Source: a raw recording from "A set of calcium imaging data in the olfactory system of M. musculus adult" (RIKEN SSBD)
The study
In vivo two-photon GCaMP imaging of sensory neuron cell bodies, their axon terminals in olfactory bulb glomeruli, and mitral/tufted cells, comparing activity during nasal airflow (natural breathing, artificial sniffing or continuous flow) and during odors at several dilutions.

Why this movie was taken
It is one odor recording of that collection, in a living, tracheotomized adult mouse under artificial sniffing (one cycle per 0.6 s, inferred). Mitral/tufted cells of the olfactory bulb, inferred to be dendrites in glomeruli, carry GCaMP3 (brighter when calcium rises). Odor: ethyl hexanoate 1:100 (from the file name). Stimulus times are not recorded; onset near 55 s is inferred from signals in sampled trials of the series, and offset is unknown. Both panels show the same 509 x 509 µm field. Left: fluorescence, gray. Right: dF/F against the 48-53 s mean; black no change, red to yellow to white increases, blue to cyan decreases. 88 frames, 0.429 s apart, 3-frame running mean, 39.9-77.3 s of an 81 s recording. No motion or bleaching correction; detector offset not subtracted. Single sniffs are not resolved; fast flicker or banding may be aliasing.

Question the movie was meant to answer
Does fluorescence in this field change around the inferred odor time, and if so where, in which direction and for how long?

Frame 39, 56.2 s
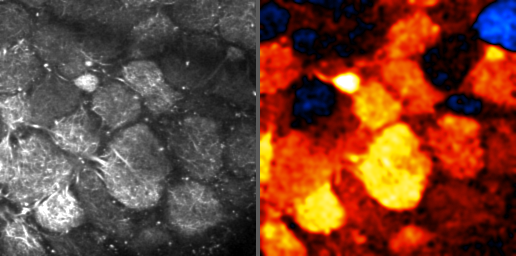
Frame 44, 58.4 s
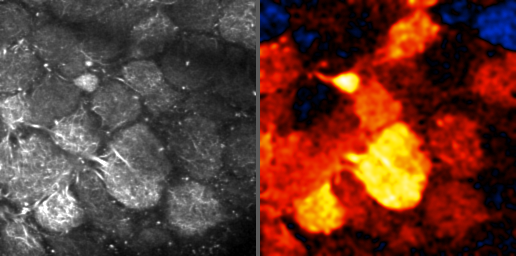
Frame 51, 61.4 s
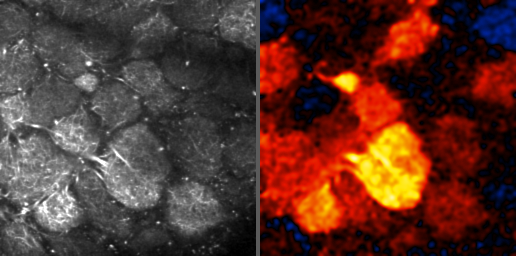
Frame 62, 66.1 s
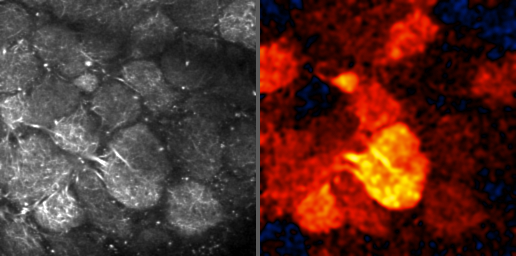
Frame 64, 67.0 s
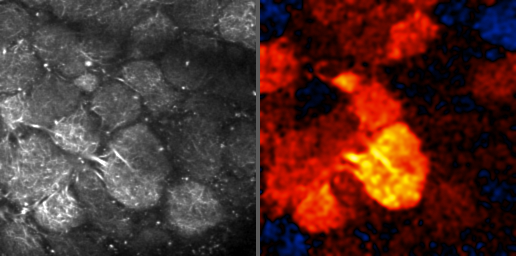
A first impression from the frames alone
Strong early excitation returns to reference during odor, then falls far below rest only at offset. Seen: about 45% excitation fades to near reference by 59 s and stays there for about 8 s. It then drops to as much as 28% below rest within 67.4-68.7 s and recovers by about 70.4 s. Simple adaptation explains the fade but not an abrupt new deficit when odor ends. Inference: near-zero signal late in the odor may be a balance of continuing excitation and inhibition, exposed when excitation stops first. Alternatively, adapted axons may lose both odor and airflow drive. A fall this deep requires substantial tonic calcium before odor.

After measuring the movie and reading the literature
Brief dip below rest when smell ends
In one mouse, a glomerulus (a smell-processing unit of the brain) is strongly excited when an odor starts, falls back almost to its resting level while the odor apparently continues, then drops about 30% below rest for 2-3 seconds when the odor apparently ends; this happens in 3 of 3 repeats, and its cause, whether adaptation or local inhibition, was not tested.

The field contains many glomeruli, the round tangles where mitral and tufted cell dendrites receive input from the nose. The one above and right of centre is excited within about a second of the inferred odor onset (+54% at 56.2 s), fades below +10% by 59.7 s, and stays about +5% until roughly 67 s. It then falls to -33% at 68.3 s and is near rest at 70.0 s. This occurs in 3 of 3 trials, with minima of -30 to -34% in the same frame. Reasonable alternative display scalings give -25 to -39%, and a running mean cannot create a dip. Lateral movement is small, and the fall scales with resting brightness within the glomerulus. Neighbours with sharp borders move the opposite way. The observation is confirmed for one glomerulus in one animal; odor offset is inferred.

It is part of a mixed offset response: 17 of 95 segments dip in all trials and 37 rise. Of 10 segments that faded to near rest, 5 dip clearly, belonging to this glomerulus and one in the lower left corner; 5 do not.

The cause is untested. Terminal imaging, inhibition block and airflow removal are not available here. The reader argued that adaptation explains the fade but not the new deficit. That does not follow: if adaptation builds an opposing influence that outlasts the odor, removing the odor leaves a brief deficit. A model fitted only to onset and fade predicts such a dip in 3 of 3 trials, with similar recovery time. But it predicts too deep a dip in 3 of 3 trials here and in 55 of 59 excited segments, by a median of 4.3-fold. Adaptation is therefore possible and simplest, not demonstrated. The selectivity of the dip leaves room for local inhibition, including the balance the reader proposed. Inhibition from neighbours that switch on at offset starts at the right time but outlasts the dip. The fall implies resting calcium signal; that airflow drives it is inferred, though such a contribution is published.

The source paper could not be read; its identity is inferred from a reference list. The nearest opened result is a 2026 study of mouse mitral/tufted dendrites, reporting suppression of odor-excited glomeruli after offset with mechanism open. Published dual imaging finds that mitral/tufted suppression usually accompanies reduced excitatory input, mildly against the balance idea. What remains is a repeatable example of a known kind, with an unusual return to rest before the dip.

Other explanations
1. Continuing excitation balanced by inhibition and exposed when excitation stops first (the reader's reading), about 23%. For: near-zero late level, abrupt dip, dip in the same structures that were excited (onset vs offset r -0.76 to -0.80), and only some faded glomeruli dip, which a simple adaptation rule does not predict. Against: no direct evidence of late excitation (late slope in target -0.03, a check, which perfect balance also predicts). Published dual imaging found suppressive mitral/tufted calcium responses nearly always accompanied by reduced glutamate signal. This weighs against lateral or feedforward inhibition, but concerned other odors and largely the odor period.
2. Lateral inhibition from glomeruli that switch on at offset, about 15%. For: the right-hand neighbour rises from the same frame (67.4 s), correlation with target -0.66. Against: it is still +22% at 70.4 s and the top group peaks around 70 s, when the target has recovered. Adapting inhibition could escape this objection.
3. Adapted receptor axons losing odor and airflow drive: a site-specific version of the leading account, included in its 50%.
4. Airflow or valve change at offset: about 8%, untestable without traces; a uniform airflow loss fits poorly because 37 of 95 segments rise.
5. Motion, focus, gain or bleaching: about 4%.

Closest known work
Nearest: PMC13066794 (passages opened): mouse mitral/tufted glomerular dendrites, GCaMP6f, awake, 5 s odors. ON and OFF maps are anticorrelated, partly because ON-responding glomeruli are suppressed after offset; authors leave adaptation, inhibition and feedback unresolved. Same: cell compartment and offset inversion; our early vs offset maps correlate at -0.41 to -0.49. Left over as possibly new: a glomerulus that first returns to near rest during the odor and then dips for 2-3 s; the passages read did not single this out, which is not proof of absence.
PMC6397952 (passages opened): mitral/tufted units signal concentration increments or decrements; adaptation or circuit mechanisms proposed. Differs: spikes, sniff-by-sniff steps.
PMC8059884 (passages opened): glutamate and calcium in the same mouse glomeruli; adapting, biphasic and suppressive responses largely mirrored in excitatory input. Differs: the offset dip is not the subject of the passages read.
PMC13116878 (passages opened): glomerulus-specific resting activity, partly from receptor-neuron and airflow-driven firing; also suppressed by anesthetics. Supports tonic activity only.
PMC5719977 (passages opened): mitral cells adapt to continuous odor, GCaMP3; no offset passage found.
PMC11908152 (opened): no passage on offset or undershoot found.
PMC3578271 (abstract only): juxtaglomerular neurons code odor offset.

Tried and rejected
Rejected: repeated frames and lateral drift; a mixture of two regions, since both parts of the target follow one course; display scaling as the source of the dip.
Came out against my reading: single linear adaptation as a quantitative rule, too deep in 55 of 59 excited segments and in 3 of 3 target trials. In seven hand-drawn regions it over-predicted the dip in 7 of 7, least in the target (-49 vs -32) and most in the hot spot (-152 vs -14).
Weak or mixed: undershoot depth across 56 excited segments is hardly related to late level (r 0.19) or peak (r -0.14); in a wider segment set, fade size and offset level correlate at -0.52. Neighbour inhibition: onset matches, duration does not.
First segmentation call failed on a library argument and was rerun. Searches ran out before sensory-neuron inhibition papers could be sought.

